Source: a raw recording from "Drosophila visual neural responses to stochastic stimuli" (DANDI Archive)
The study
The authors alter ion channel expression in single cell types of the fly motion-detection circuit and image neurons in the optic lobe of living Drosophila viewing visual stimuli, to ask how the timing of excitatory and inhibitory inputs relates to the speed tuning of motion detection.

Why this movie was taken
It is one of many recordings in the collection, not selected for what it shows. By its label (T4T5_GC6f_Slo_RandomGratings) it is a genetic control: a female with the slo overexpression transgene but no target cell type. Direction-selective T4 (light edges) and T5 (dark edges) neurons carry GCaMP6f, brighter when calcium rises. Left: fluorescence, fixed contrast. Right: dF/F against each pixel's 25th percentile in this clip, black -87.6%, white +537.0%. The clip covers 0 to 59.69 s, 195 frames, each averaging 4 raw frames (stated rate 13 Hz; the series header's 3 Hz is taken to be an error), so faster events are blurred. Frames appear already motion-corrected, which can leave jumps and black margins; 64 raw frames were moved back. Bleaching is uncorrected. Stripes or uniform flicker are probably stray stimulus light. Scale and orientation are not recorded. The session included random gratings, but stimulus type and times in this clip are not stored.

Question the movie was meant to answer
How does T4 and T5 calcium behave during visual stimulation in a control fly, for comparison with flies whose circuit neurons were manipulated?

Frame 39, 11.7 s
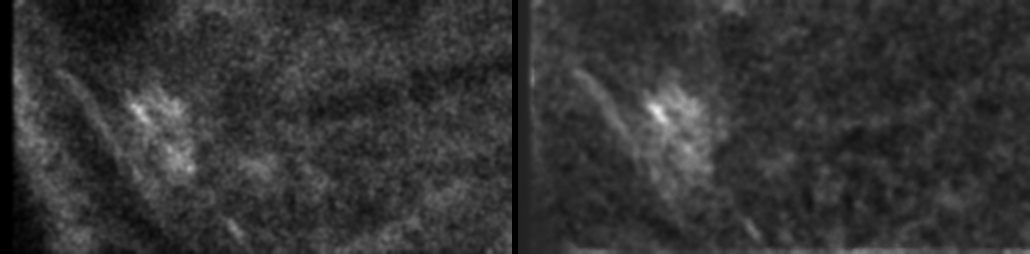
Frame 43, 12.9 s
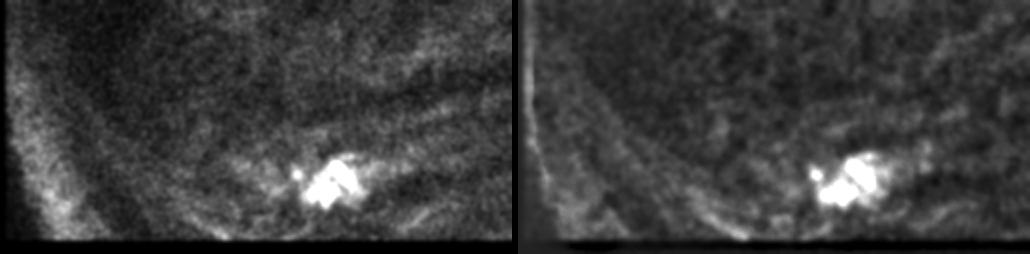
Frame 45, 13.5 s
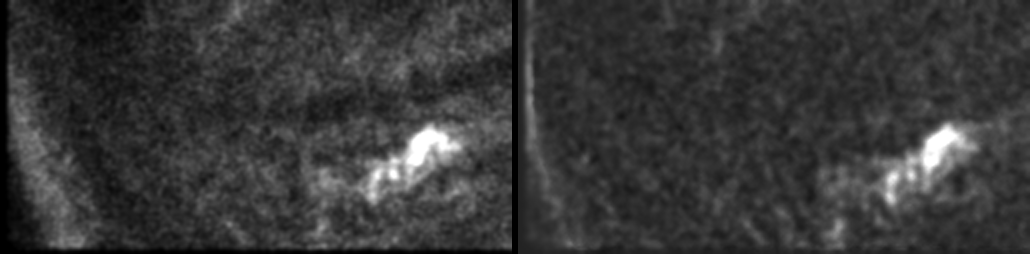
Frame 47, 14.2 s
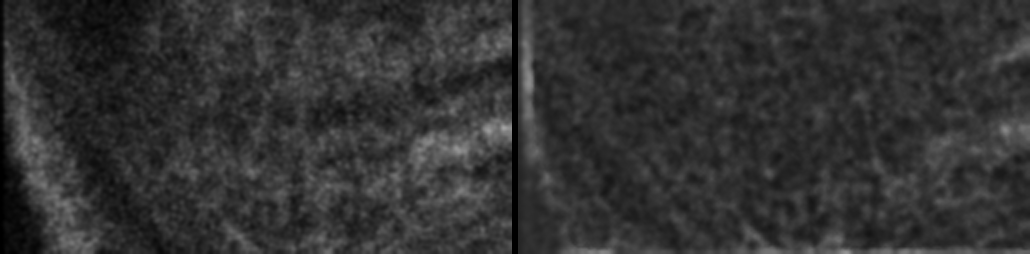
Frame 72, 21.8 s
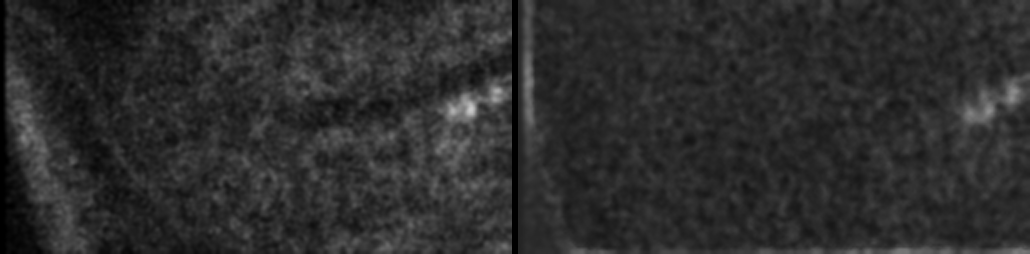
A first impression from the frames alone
The dendritic strip answers alternate waves, while the terminals answer all four. Seen: the strip rises about threefold in the first and third waves, with a travelling active zone, and barely changes in the second and fourth, although terminals fire each time along the matching band. In the fourth wave the tissue was at its resting position, so loss of focus does not explain the silence. Known: T4 and T5 dendrites lie in separate neuropils and prefer light and dark edges respectively. Inference: the strip holds one type only, and successive edges in each direction alternate contrast. If so, T4 and T5 signals could be separated in a recording with a shared sensor and a lost stimulus log.

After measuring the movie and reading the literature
Motion-cell input layer answers every other wave
In four of five flies clearly, and in the fifth weakly, a strip of nerve tissue that is probably the input layer of the light-edge motion cells brightens strongly on the first and third of four sweeping waves and little on the second and fourth, as expected if light and dark edges took turns.

T4 and T5 cells send axons to the same layers of the lobula plate but keep their dendrites apart, T4 in the innermost medulla and T5 in the lobula. T4 prefers light edges and T5 dark ones. A dendritic layer should therefore favour one contrast, while the shared terminals answer both. Whether that is what happens here cannot be proved, because the stimulus log that would give edge polarity is missing.

The pattern itself is there. Four waves cross the terminals near frames 40, 80, 112 and 151: two left to right, then two right to left in a neighbouring band. The curved strip at the left edge rises by 2.33 and 1.99 dF/F in waves 1 and 3, against 0.35 and 0.10 in waves 2 and 4. All 14 strip tiles obey this rule; only 29 of 133 responsive terminal tiles do. Activity travels down the strip in wave 1 and up it in wave 3, as a retinotopic response should.

It is not made by processing. The even/odd ratio is the same without my registration and with other outlines, and clipping understates the odd waves. Strip brightness before each wave was similar, which argues against lost focus.

Three of four other flies with a strip repeat it clearly. The fourth has the same ratio, but its odd-wave responses are no larger than its other strip rises. Terminals contrast with the strip in four of five flies; in rec_15983355 they too favour odd waves. A sixth fly has no identifiable strip.

Several measurements count against a tidy story. Wave 2 is small, not absent, in three flies, and clearly above noise in two of them. T4 is reported to have small responses to dark motion, and scatter could add to this. The strip also brightens slowly outside the waves, in the main movie at frames 85-100, without explanation. Only two waves per class fall in the clip.

My reading is one dendritic type with contrast alternating within each direction, most likely T4 with waves 1 and 3 light. T5 with the labels reversed remains possible.

The biology is known. The nearest paper opened, PMC10673857, separates T4 from T5 by imaging their dendrites in medulla and lobula from a shared driver line. PMC13211874 opens T4/T5 recordings with light and dark edges to sort terminals. The source paper could not be opened. What is left is practical: the strip might recover edge order where the log is lost, and that needs a log to validate.

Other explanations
1. T5 dendrites in the lobula, odd waves dark: same pattern, labels reversed. Position argues against it but nothing measured excludes it; about 10%.
2. Another stimulus difference (speed, contrast strength, or different fields of view) rather than polarity. Terminals are swept in all four waves, and in rec_15982739 nearly as strongly in even ones (0.89) while the strip is 0.07, which argues against it; strip and terminal receptive fields were not mapped. About 7%.
3. Focus or motion. Against: similar pre-wave brightness in the main movie, unregistered ratios 0.06-0.10 in 5 of 5, same timing across flies. About 3%. Shifts of up to 14 px in wave 2 in rec_15982739 weaken the check there.
4. Adaptation on every second wave. Against: wave 3 is strong after about 9.5 s, while wave 2 is weak after about 12 s. About 2%.
5. Scattered light from terminals. Against: even waves would then show in the strip in proportion. About 1%; it may explain part of the small wave-2 rise.

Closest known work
Nearest: PMC10673857 (passages opened). It images T4 dendrites in the medulla and T5 dendrites in the lobula, 'locations where the cells can be unambiguously identified from a shared driver line'; T4 ROIs prefer light edges and T5 ROIs dark, with small opposite-contrast responses. Same: separation by dendritic neuropil with one shared sensor. Differs: red sensor and a known stimulus.
PMC13211874 (passages opened): T4/T5 GCaMP6f recordings start with light and dark edges in four directions to sort terminals by contrast and layer. Differs: terminals, not dendrites.
PMC5582866 (passages opened): T4 and T5 dendrites lie in separate neuropils, terminals share four direction layers.
PMC8371135 (passages opened): background on T4/T5 contrast preference.
Left as new: only the use of the strip to recover edge order in recordings that lack a stimulus log.

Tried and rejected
Could processing make it? My registration: no, unregistered ratios are 0.104, 0.064, 0.061, 0.067, 0.057. ROI choice: no, narrow, wide and displaced ROIs give 0.04-0.11. Averaging 4 raw frames blurs the waves but treats all four alike. Display clipping shrinks the effect in the main movie. Single-plane imaging cannot show other depths. The excerpt holds only four such waves, two per class, so alternation beyond them is untested.
Translated strip ROI: low ratios extend across the gap beside the strip (0.03-0.19 out to 84 px) and terminal positions give 0.47-1.15 in the main movie, but 0.06-0.19 everywhere in rec_15983355, and as low as 0.16 at the far right of rec_15982438.
Other measurements against: slow strip rises near frames 30 and 190 in three flies (up to 0.69 and 1.54 dF/F), near 95-106 in rec_15982438 (0.54) and at 85-100 in the main movie (0.92). I could not assign these to a stimulus. In rec_15982438 the strip rises before the wave-3 peak and its wave-1 travel is noisier (r 0.61).
My first report said shifts in wave 2 were at most 4 px; the window reaches 8 px.

